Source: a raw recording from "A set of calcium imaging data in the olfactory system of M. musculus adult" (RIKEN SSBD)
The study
In vivo two-photon GCaMP imaging of sensory neuron cell bodies, their axon terminals in glomeruli, and mitral/tufted cells, comparing activity during nasal airflow and during odors at several dilutions.

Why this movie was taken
It is one trial of a valeraldehyde/benzaldehyde concentration series that also includes a blank. The mouse is living and tracheotomized, with artificial sniffing, one cycle per 0.6 s (inferred). GCaMP3 reports calcium in mitral/tufted cells (dendrites in glomeruli, inferred). Odor: benzaldehyde 1:300 (from the file label). Stimulus and sniff times are not recorded; odor onset at about 55 s is inferred from other sampled trials, and offset is unknown. Both panels show the same 509 x 24 µm strip, 768 pixels wide (about 0.66 µm per displayed pixel, enlarged 3x). Top: gray fluorescence, fixed contrast, lightly smoothed. Bottom: dF/F against the mean of 48-53 s, 4 µm blur: black no change, red +30%, yellow +80%, white +150% or more, blue -25%, cyan -50%. 207 frames, 0.106 s apart, each the mean of 3 scans, cover 48.0-69.8 s of a 73 s recording. Detector offset is not subtracted; motion and bleaching are not corrected, so drift can mimic dF/F changes.

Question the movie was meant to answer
Does fluorescence in this strip change around the inferred odor time, and if so where, in which direction and for how long?

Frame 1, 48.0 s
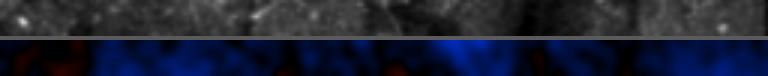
The strip crosses the glomerular layer of the olfactory bulb, where mitral and tufted cells probably contribute most of the GCaMP3 signal through their apical dendritic tufts. Inside each glomerulus, axons of sensory neurons expressing one receptor type release glutamate onto these tufts. Depolarization lets calcium in and GCaMP3 brightens, while periglomerular and short-axon cells can inhibit the tufts, so an odor may raise or lower the signal. Sensory neurons also respond to airflow in many preparations, so artificial sniffing alone can drive the bulb rhythmically. The trial asks which tufts benzaldehyde at 1:300 changes beyond that drive.

The tissue is now about 7 s before the inferred odor onset. Textured patches of neuropil, probably glomeruli or parts of them, are separated by dark gaps that may be blood vessels or sparsely labelled tissue; a few bright puncta could be dendrites or small somata. Most patches sit slightly below their own 48-53 s average, one more clearly, with only small spots above it. This fits a low phase of sniff-locked activity, when calcium has fallen between inhalations, but one frame cannot separate that from noise, tissue movement or slow drift. It is not evidence of odor-driven inhibition.

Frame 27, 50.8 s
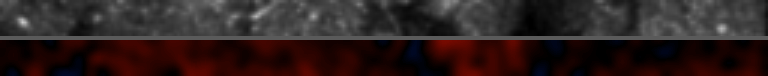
Before the odor, the tufts' calcium rises and falls around a steady level about every 0.6 s, probably under the rhythmic drive of artificial sniffing. Most neuropil patches peak together near 48.3, 49.0, 49.5, 50.1 and 50.8 s, each time about 4-10% above average with troughs about as far below; the patch before the broad dark gap swings most, up to about +15%. Slow drift cannot produce such regular cycles.

The patches do not move quite as one. The end patch beyond the broad dark gap peaks about 0.1 s after the others, so it is highest at 48.4 s, when they are already falling, and lags again at 50.8 s. A lag that follows a patch border suggests a glomerulus with its own sniff timing, as reported in other bulb recordings. Puncta and the oblique process, probably a dendrite, hold position, arguing against sideways motion, though axial movement remains possible. Without recorded sniff times the link to airflow is inferred. Any odor response must exceed or outlast these swings.

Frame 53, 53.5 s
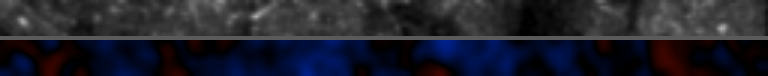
The tufts keep cycling around nearly the same calcium level, with no sustained shift about 1.5 s before the inferred odor onset. Most patches peak again near 51.4, 52.0, 52.6 and 53.2 s, continuing the 0.6 s cycle seen earlier, so sniff-locked input remains the likeliest drive. The low state at 53.5 s falls where the next trough is due and is not inhibition.

The glomerular differences persist. The patch bordering the broad gap swings widely, from about +13% at 51.3 s to about -12% at 52.8 s, and its highs shrink after 51.4 s. It still peaks in step with its neighbour across that gap, so the two share their sniff timing at this stage. The end patch again lags the others by about 0.1 s and is still raised at 52.1 s, when they have fallen. Slower sensory input or local inhibition could set that lag; whole-field motion would not readily shift one patch's timing, though uneven axial motion could contribute.

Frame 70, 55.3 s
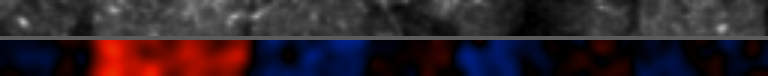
One glomerulus, about 100 µm across, now brightens strongly, probably the onset of its benzaldehyde response. It is low with its neighbours at 54.7 s and mildly raised with them at 55.0 s. At 55.3 s it climbs to about +20% on average and +30% in places, while the others, including the adjoining patch, sit in a sniff trough just below baseline. The rise fills the neuropil and stops at the dark gap on one side and the border beside the oblique process on the other. That is expected if one receptor's sensory axons release glutamate onto the tufts sharing that glomerulus, and it argues against bulk motion. It is about twice its earlier sniff peaks, but must persist to confirm a response.

Until then the 0.6 s sniff cycle runs on unchanged in the other patches. The patch before the broad dark gap cycles about a slowly sinking level from 53.5 s, with lows reaching about -15% at 54.6 s. This began before the inferred onset, so it is not evidence of odor-driven inhibition.

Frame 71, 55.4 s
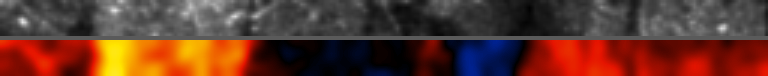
Benzaldehyde is probably now recruiting more glomeruli, about 0.1 s after the first. The leading glomerulus climbs from about +20% to +45-80%, steepest along its border with the dark gap, so calcium in its tufts is still accumulating. Its two borders hold. The tissue across that gap and the patches beyond the broad dark gap jump from near baseline to roughly +15-35%. Sensory axons with lower affinity for the odor, or slower input, could explain this later, weaker start, although the next sniff peak is due about now and one frame cannot show persistence.

Recruitment is uneven: the patch beside the oblique process is only back at baseline, and the one before the broad gap remains about 10% low. Neighbours differing in sign argue against whole-field motion. That low patch may lack excitatory input or be held down by periglomerular inhibition, but its level was already sinking before the inferred onset and has not clearly deepened.

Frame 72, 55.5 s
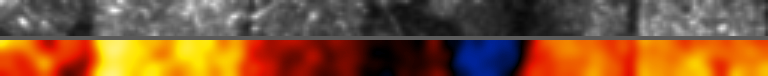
The odor-driven wave of excitation is still building and now exceeds every pre-odor swing in several glomeruli. Tufts in the leading glomerulus climb to about +60-100%, brightest beside the dark gap. The end patch rises faster, from about +17% to +55%, and overtakes the patch next to it across the thin dark line. Continuing glutamate release from sensory axons probably drives this, with GCaMP3's slow rise smoothing the calcium increase.

The patch beside the oblique process, at baseline 0.1 s ago, reaches about +10-25%. Its rise is strongest beside the leading glomerulus and fades away from it. Weak direct input, excitation spreading between glomeruli or out-of-focus light could each explain that; a sniff peak is also due about now.

The patch before the broad gap slips from about -10% to -12% at the moment when its own sniff peak is due. On every earlier cycle its calcium rose here, so it is failing to respond to this sniff. That is early evidence for odor-linked suppression or lost input, which must outlast this sniff to count.

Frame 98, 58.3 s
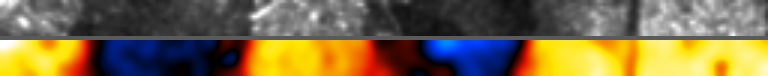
Benzaldehyde is now producing glomerulus-specific time courses: transient excitation, sustained excitation pulsed by sniffing, and probable suppression. The leading glomerulus peaks near 55.9 s above +100%, drops to about +30% by 56.9 s, crosses baseline near 58.0 s and ends about 5% below it. Its neighbours stay high, so odor offset or bleaching cannot readily explain this. Sensory adaptation could end the excitation, or inhibition by periglomerular or short-axon cells could cut it off.

The other excited tufts follow each sniff with a large calcium swing. The patch beside the oblique process cycles every 0.6 s between about +50-65% and +100-120%, so its +70% at 58.3 s is a trough, not decline. Spillover from the leader is unlikely, because it stays bright while the leader collapses. The end patch peaks near +130% and still reaches +100%.

The low patch settles about 15-18% below baseline, deeper in one spot, and its sniff swings vanish. Drift could lower its level but would not readily abolish its rhythm, so odor-linked inhibition or loss of sniff drive is favoured.

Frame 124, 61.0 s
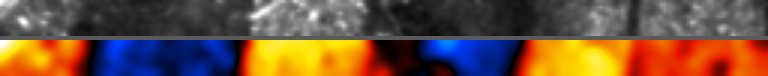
The glomeruli diverge further: excitation fades in the end patch while suppression settles in the leading one. The end patch's sniff peaks fall from about +110% to +55% and its troughs from about +75% to +35% by 60.6 s, whereas its neighbour across the thin dark line still peaks near +95-110% on every sniff. The end patch's sensory axons are probably adapting or being presynaptically inhibited; odor offset alone would not readily explain such different neighbours.

The patch beside the oblique process declines more slowly. It swings with each 0.6 s sniff, its peaks slipping from about +118% to +82% and its troughs from about +60% to +40%. The tissue beyond the leader pulses on the same rhythm, so each sniff still renews the tufts' excitation.

The leader's last slightly raised margin falls below baseline by 59.2 s, and it sinks to about 13% low with almost no sniff swing. That persistence favours sustained inhibition or lost drive over a brief undershoot. The other low patch holds near -15 to -18%, equally flat, and the sharp borders argue against uniform bleaching.

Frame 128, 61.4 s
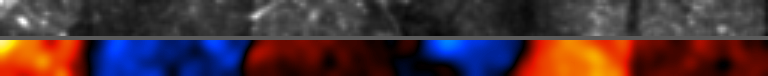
The tufts beside the oblique process now lose most of their excitation, falling steadily from about +75% to +10% in 0.4 s, well below their previous sniff trough near +40%. Their input has probably stopped abruptly: such a steep fall leaves little time for continued glutamate release and may approach GCaMP3's own decay rate, with periglomerular inhibition possibly helping. The neuropil dims while the oblique process and puncta stay sharp and in place, so loss of focus is unlikely.

The end patch falls with it, from about +38% to +11%, but its neighbour across the thin line keeps about +50% and the tissue beyond the leader about +45%. The near-simultaneous declines suggest a shared cause, either a deep sniff trough or odor offset, with each glomerulus keeping its own depth or decay. A rebound on the next sniff would favour the trough.

The leader and the other low patch stay suppressed, so inhibition or lost baseline drive has not yet lifted. This does not rule out offset, because recovery could lag.

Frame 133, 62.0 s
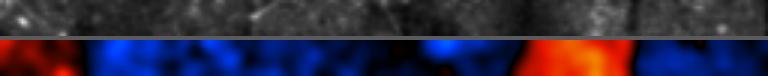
Odor drive has probably ended for the end patch and the patch beside the oblique process. A 0.6 s interval should contain a full sniff, yet neither rebounds: both slide from about +10% through baseline by 61.6-61.8 s and settle near -10%. This weakens the sniff-trough reading and favours odor offset, though local adaptation remains possible. Their slight undershoot could reflect lingering periglomerular inhibition or reduced baseline sniff drive, but bleaching or axial drift could produce a drop this small.

Across the thin dark line, the neighbouring glomerulus is still receiving input. It brightens from about +40% to +67% by 61.8 s, then eases back, so slow GCaMP3 decay alone cannot explain its persistence. Its sensory axons may respond to residual odor on each sniff. The tissue beyond the leader falls to about +12%, pausing near 61.8 s, perhaps with that same sniff.

The patch before the broad gap is already lifting, from about -14% to -7% by 61.6 s and -8% now, as expected if its suppression depends on the odor. The leader stays about 15% low.

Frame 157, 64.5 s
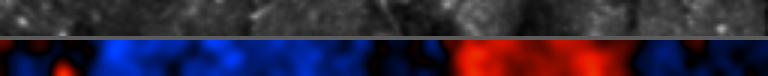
The glomerulus before the broad dark gap is now released from suppression, as expected if odor-linked inhibition lifts after offset. It reaches baseline by 62.1-62.8 s and its sniff swings return, peaking at 63.3, 63.9 and 64.5 s at about +20-27%. Its troughs now stay above baseline, so post-inhibitory rebound or stronger airflow drive may add to the recovered rhythm.

Its peaks coincide with the troughs of the glomerulus across the broad gap, which swings every 0.6 s between about +60% and +25% as residual excitation wanes. Before the odor these two peaked together. Projecting the 0.6 s cycle forward, the released glomerulus is back on its old beat, while its neighbour has moved by about half a cycle. Lingering odor input arriving at another point of the airflow cycle, or altered inhibition, could shift it; shared motion or a fixed difference in input timing could not.

Recovery is uneven: the end patch nears baseline and the tissue beyond the leader fades to about zero, but the leader stays near -15% and the patch beside the oblique process near -13%, both almost without sniff swings.

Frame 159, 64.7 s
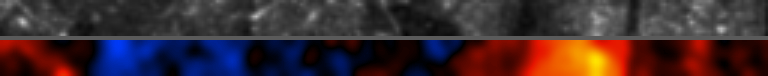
A new sniff is probably reaching the bulb, and the tufts respond with different timing. The glomerulus across the broad dark gap leads, rising from about +20% to +35% by 64.6 s and +50% by 64.7 s, brighter in its core, while most others barely move until the second step. Then the end patch and the tissue beyond the leader rise to about +10%, and the patch beside the oblique process jumps from about -12% to just below baseline. Earlier or stronger sensory input, perhaps from residual odor, could explain the lead.

That patch had stayed about 13% low, nearly flat, for over 2 s, so this is its first clear sniff response since the excitation ended. Its low level is reversible, which bleaching would not allow. The leader lifts by only 3-4% and stays near -12%.

The released glomerulus falls from about +27% to +12% as its neighbour climbs, so its high was a sniff peak riding on a raised level. The opposite phases recur although these two peaked together before the odor; a shift in the neighbour's input or mutual inhibition could underlie this.

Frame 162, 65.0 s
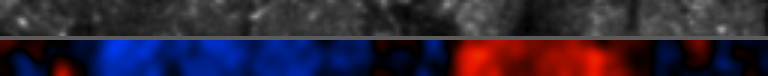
The sniff-driven rise has passed through most tufts, while the released glomerulus before the broad dark gap rises in its turn. Across the gap, its neighbour falls steadily from about +50% to +20%. The end patch and the tissue beyond the leader return to around baseline, and the patch beside the oblique process goes back to about -10%. This quick reversal supports a brief sniff-locked calcium transient rather than recovery.

The released glomerulus dips to about +4% at 64.8 s, starts up at 64.9 s and reaches about +24% by 65.0 s, close to one 0.6 s cycle after its last peak and still on the beat it kept before the odor. It is therefore not delayed; the other tufts peak half a cycle away from their earlier timing. Its neighbour falls before it rises, so inhibition from the released glomerulus cannot easily start that fall; relief from the neighbour's inhibition could still help the rise.

The leader settles back to about -15% throughout, so its suppression or lost drive outlasts another sniff, though slow drift could contribute.

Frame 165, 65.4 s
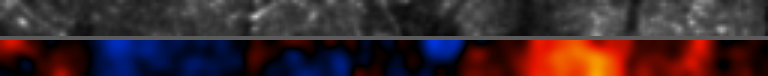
The next sniff is probably driving the tufts again, in nearly the same order as the last. Across the broad dark gap, the leading neighbour climbs from about +20% at 65.1 s to +40% by 65.4 s, more in its core, roughly one 0.6 s cycle after its 64.7 s high. The patch beside the oblique process recovers by 65.2 s from about -12% to slightly below baseline, as it did on the previous sniff. The end patch and the tissue beyond the leader follow at 65.4 s, averaging about +10%. This repetition strengthens the case for sniff-locked input over drift.

The released glomerulus holds about +25% until 65.1 s, then falls to about +7% as its neighbour rises. Its own peaks are also one cycle apart. The two now alternate steadily, yet they peaked together before the odor, so a fixed difference in sensory input timing cannot explain the opposite phases; the neighbour's residual odor drive may peak at another point in the airflow cycle, and its inhibition could add to the fall.

The leader lifts from about -17% to -8%, so it still receives weak sniff drive on a lowered baseline.

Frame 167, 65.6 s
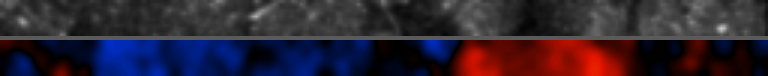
The sniff-evoked rise is now fading from the early tufts while the released glomerulus starts its own, repeating the sequence seen between 64.7 and 65.0 s. Across the broad dark gap, its neighbour drops from about +40% to +20%, and the end patch and the tissue beyond the leader return to around baseline, probably as sensory glutamate release pauses and calcium is cleared from the tufts.

The released glomerulus holds about +6% at 65.5 s and climbs to about +18% at 65.6 s, close to one 0.6 s cycle after its 65.0 s rise. It keeps its regular beat, still that of the pre-odor cycle. Its neighbour begins falling one 0.1 s step before it rises, so relief from lateral inhibition could help this rise, while inhibition from the released glomerulus is unlikely to start the fall.

The leader sinks back to about -12% and the patch beside the oblique process to about -7%. The latter's troughs are becoming shallower, so its baseline is probably recovering; the leader's lowered baseline shows no clear recovery yet, whether from lasting inhibition, lost drive or slow drift.

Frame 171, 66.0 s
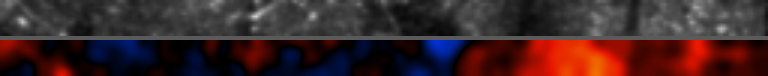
A third similar sniff sequence now passes through the tufts, and the leader joins it more clearly. The released glomerulus completes its rise, reaching about +32% at 65.7 s, one 0.6 s cycle after its last peak, then falls to about +8% by 66.0 s. Across the broad dark gap, its neighbour bottoms near +15% at 65.7 s, starts up at 65.8 s and reaches nearly +40%. The end patch, the tissue beyond the leader and the patch beside the oblique process follow from 65.9 s. Because these distant glomeruli rise together, a shared sniff volley probably explains the neighbour's rise, although relief from inhibition could add to it.

The leader climbs from about -14% to just below baseline within 0.3 s, a little further than on the previous sniff, lifting least beside its dark gap. Such a fast rise suggests returning sniff drive. It rises with the neighbour rather than with the released glomerulus, so its returning rhythm also sits about half a cycle from its pre-odor beat. Bleaching alone cannot explain its low state, but lasting recovery is unproven.

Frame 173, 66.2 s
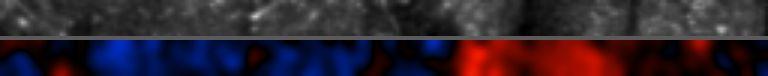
The sniff-evoked rise is ending in the early tufts, and the released glomerulus starts its own for a fourth time. Across the broad dark gap, its neighbour falls from about +35% through 66.1 s to +17%, and the end patch and the tissue beyond the leader return to around baseline, probably as sensory glutamate release pauses.

The released glomerulus barely changes at 66.1 s, then jumps to about +22% at 66.2 s, roughly one 0.6 s cycle after its 65.6 s rise. Its neighbour again falls first, so inhibition from the released glomerulus is unlikely to start that fall. Steady sniff input on its unchanged beat, perhaps with relief from inhibition, fits its own rise.

The leader loses its brief lift within 0.2 s, returning to about -9%, while the patch beside the oblique process sinks to about -6%. Both sit higher than at the equivalent point before 65 s, so their baselines may be starting to recover; the leader's lift was a sniff transient on a still-lowered level, although breathing-linked axial motion could mimic swings this small.

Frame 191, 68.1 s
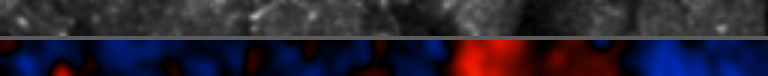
The leader is now recovering its sniff-driven excitation, while the last odor-linked elevation fades across the broad dark gap. Over three sniff cycles the leader's highs climb from near baseline at 66.5 s to about +8-11% at 67.1 and 67.8 s, and its lows become shallower, from about -12% to -5%. Inhibition probably lifts, or its sensory axons regain their airflow drive. One-way drift or bleaching would not do this. The rhythm is not simply restored: its peaks fall about half a cycle from where they came before the odor, together with those of the other formerly excited patches.

The neighbour across the gap still alternates with the released glomerulus, but its lows fall from about +12% to +6% and its highs from about +30% to +20%. Fading residual odor input fits this. The released glomerulus still peaks at about +23-32%, so its sniff response does not fade in parallel.

The end patch sinks to about -10% by 68.1 s. A blank trial loses about 5% there, so part of this fall may not need the odor; delayed inhibition, reduced drive or local axial drift could add the rest.

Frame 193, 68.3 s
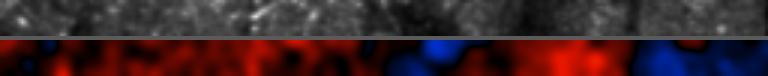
A new sniff is probably exciting the tufts, and the leader now responds strongly. It stays about 5% low at 68.2 s, then rises to about +10% across nearly its whole width by 68.3 s, matching its earlier recovering highs. The patch beside the oblique process starts one step sooner, climbing from slightly below baseline to about +7% at 68.2 s and holding there. A border between early and later responders argues against tissue motion. Before the odor the leader peaked slightly ahead of this patch, so their order has reversed and cannot reflect fixed input delays.

The opposite phases persist. The released glomerulus falls from about +23% to +4% while its neighbour across the broad dark gap rises from about +6% to +21%, so that neighbour still receives sniff drive even though its lows have nearly returned to baseline.

The end patch, which joined earlier sniffs, stays mostly 5-15% low and lifts only slightly. Local inhibition or weakened input could explain this, though its rise may simply come later and local axial drift remains possible.

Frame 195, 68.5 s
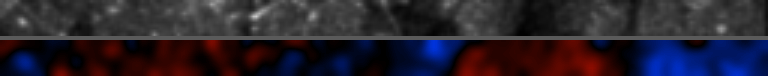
The sniff-evoked excitation is now fading across the early tufts, roughly in the order it arrived. The patch beside the oblique process, which rose first, falls first, from about +9% to +5% at 68.4 s and baseline by 68.5 s. The leader holds about +10-12% through 68.4 s, then drops to about +5%, still above the lows it had after the odor. This matching offset supports separately timed responses in the two glomeruli, with the leader's baseline probably near recovery.

Across the broad dark gap, the neighbour falls from about +21% to +12% by 68.4 s, while the released glomerulus stays near baseline and only reaches about +7% at 68.5 s. The fall again comes first, so inhibition from the released glomerulus is unlikely to cause it; the released glomerulus rises on its regular 0.6 s beat, perhaps helped by relief from inhibition.

The end patch sinks to about -11% instead of rising late, weakening that suggestion from the previous note; reduced drive, inhibition or local axial drift remain possible.

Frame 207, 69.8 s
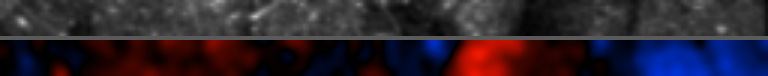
Sniff-locked excitation has returned to most tufts, while the end patch stays low as this sequence ends. The leader now swings from just below baseline at 68.7 and 69.3 s to highs of about +15% at 69.0 s and +21% at 69.6 s, one 0.6 s cycle apart. Its odor-linked suppression has evidently lifted, and highs above its pre-odor peaks may be rebound. The patch beside the oblique process is raised at 69.4 s while the leader is still low, again leading it. Both remain about half a cycle or slightly less from their pre-odor beat, so the odor's effect on timing outlasts its effect on level.

Across the broad dark gap, the neighbour's swings shrink to between baseline and about +12%, so its residual odor drive has nearly gone. The released glomerulus still alternates with it, reaching about +20-25% even though its neighbour now swings weakly. That makes strong ongoing inhibition from the neighbour a less likely cause.

The end patch remains about 13% low without a clear sniff cycle, so a late rise is no longer expected. Delayed inhibition, lost drive or local axial drift could explain this, and a blank trial also loses about 5% there.

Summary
In the olfactory bulb's glomeruli, sensory axons release glutamate onto mitral/tufted dendrites, while local interneurons can inhibit them. Before odor (48.0-55.0 s), calcium in the tufts cycled every 0.6 s about a steady level, probably driven by artificial sniffing; most glomeruli peaked together and the end patch lagged by about 0.1 s. From 55.3 s one glomerulus, the leader, brightened, and most others followed within about 0.2 s. The leader passed +100% near 55.9 s and lay below baseline from 58.1 s. The patch beside the oblique process, the end patch and its neighbour across the thin dark line stayed excited longer, pulsing with each sniff, while the glomerulus before the broad dark gap settled about 15-18% low and lost its sniff swings. Between 61.0 and 61.8 s the first two lost their excitation, probably at odor offset. The neighbour's faded only by about 68-69 s. The suppressed glomerulus began lifting at 61.5 s and was cycling again by 63.2 s; the leader recovered by 67-68 s. Sniff swings then ran about half a cycle out of step with that glomerulus in most others. The end patch finished about 13% low.

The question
Yes, within one trial. Fluorescence changes just after the inferred odor time, and the direction depends on the glomerulus. Most brighten from 55.3-55.5 s: the leader for about 2.7 s, the patch beside the oblique process and the end patch for about 6 s, and the end patch's neighbour for about 13 s. The glomerulus before the broad gap is low until about 61.5-62 s. Its level had sunk slightly before the odor, but it missed the sniff peak due at 55.5 s and lost its rhythm until offset, so odor-linked suppression is likely. The leader's suppression lasts from about 58 to 67 s. The series' blank shows only weak rises, averaging below 20%, within about 55.3-61.5 s, with no such suppression, and the 1:100 trial repeats the main pattern. This ties the large changes to benzaldehyde. Odor times remain unrecorded, and uncorrected axial motion makes the smallest decreases uncertain; the blank's end patch also falls about 5%.

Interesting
1. The leader's excitation collapsed within about 2 s, then stayed suppressed for roughly 9 s, at first while others remained excited. At 1:100 the collapse repeats and the suppression lasts to the end. Strong input may have adapted its sensory axons or recruited lasting inhibition. The time course is fairly certain, the mechanism is not. Imaging axon terminals and tufts together, with GABA receptors blocked, would separate these.

2. The glomerulus before the broad gap and its neighbour peaked together before the odor and alternated after it. Projecting the 0.6 s cycle, the former kept its beat while the neighbour, the leader and others moved by nearly half a cycle; the blank shows no such shift. Fixed input latencies cannot explain this. Residual odor, adaptation or altered inhibition may shift timing. I am fairly sure of the shift, not its cause. Recording airflow, varying sniff rate and blocking inhibition would test it.

3. Odor-linked excitation ended at very different times. At 1:100 the end patch collapsed sooner and its neighbour stayed excited to the end, so dose shortens one response and prolongs the other. Adaptation or inhibition in the first and residual odor on higher-affinity receptors in the second could explain this. Confidence is moderate from two trials. Measured odor offset and repeated dilutions would help.

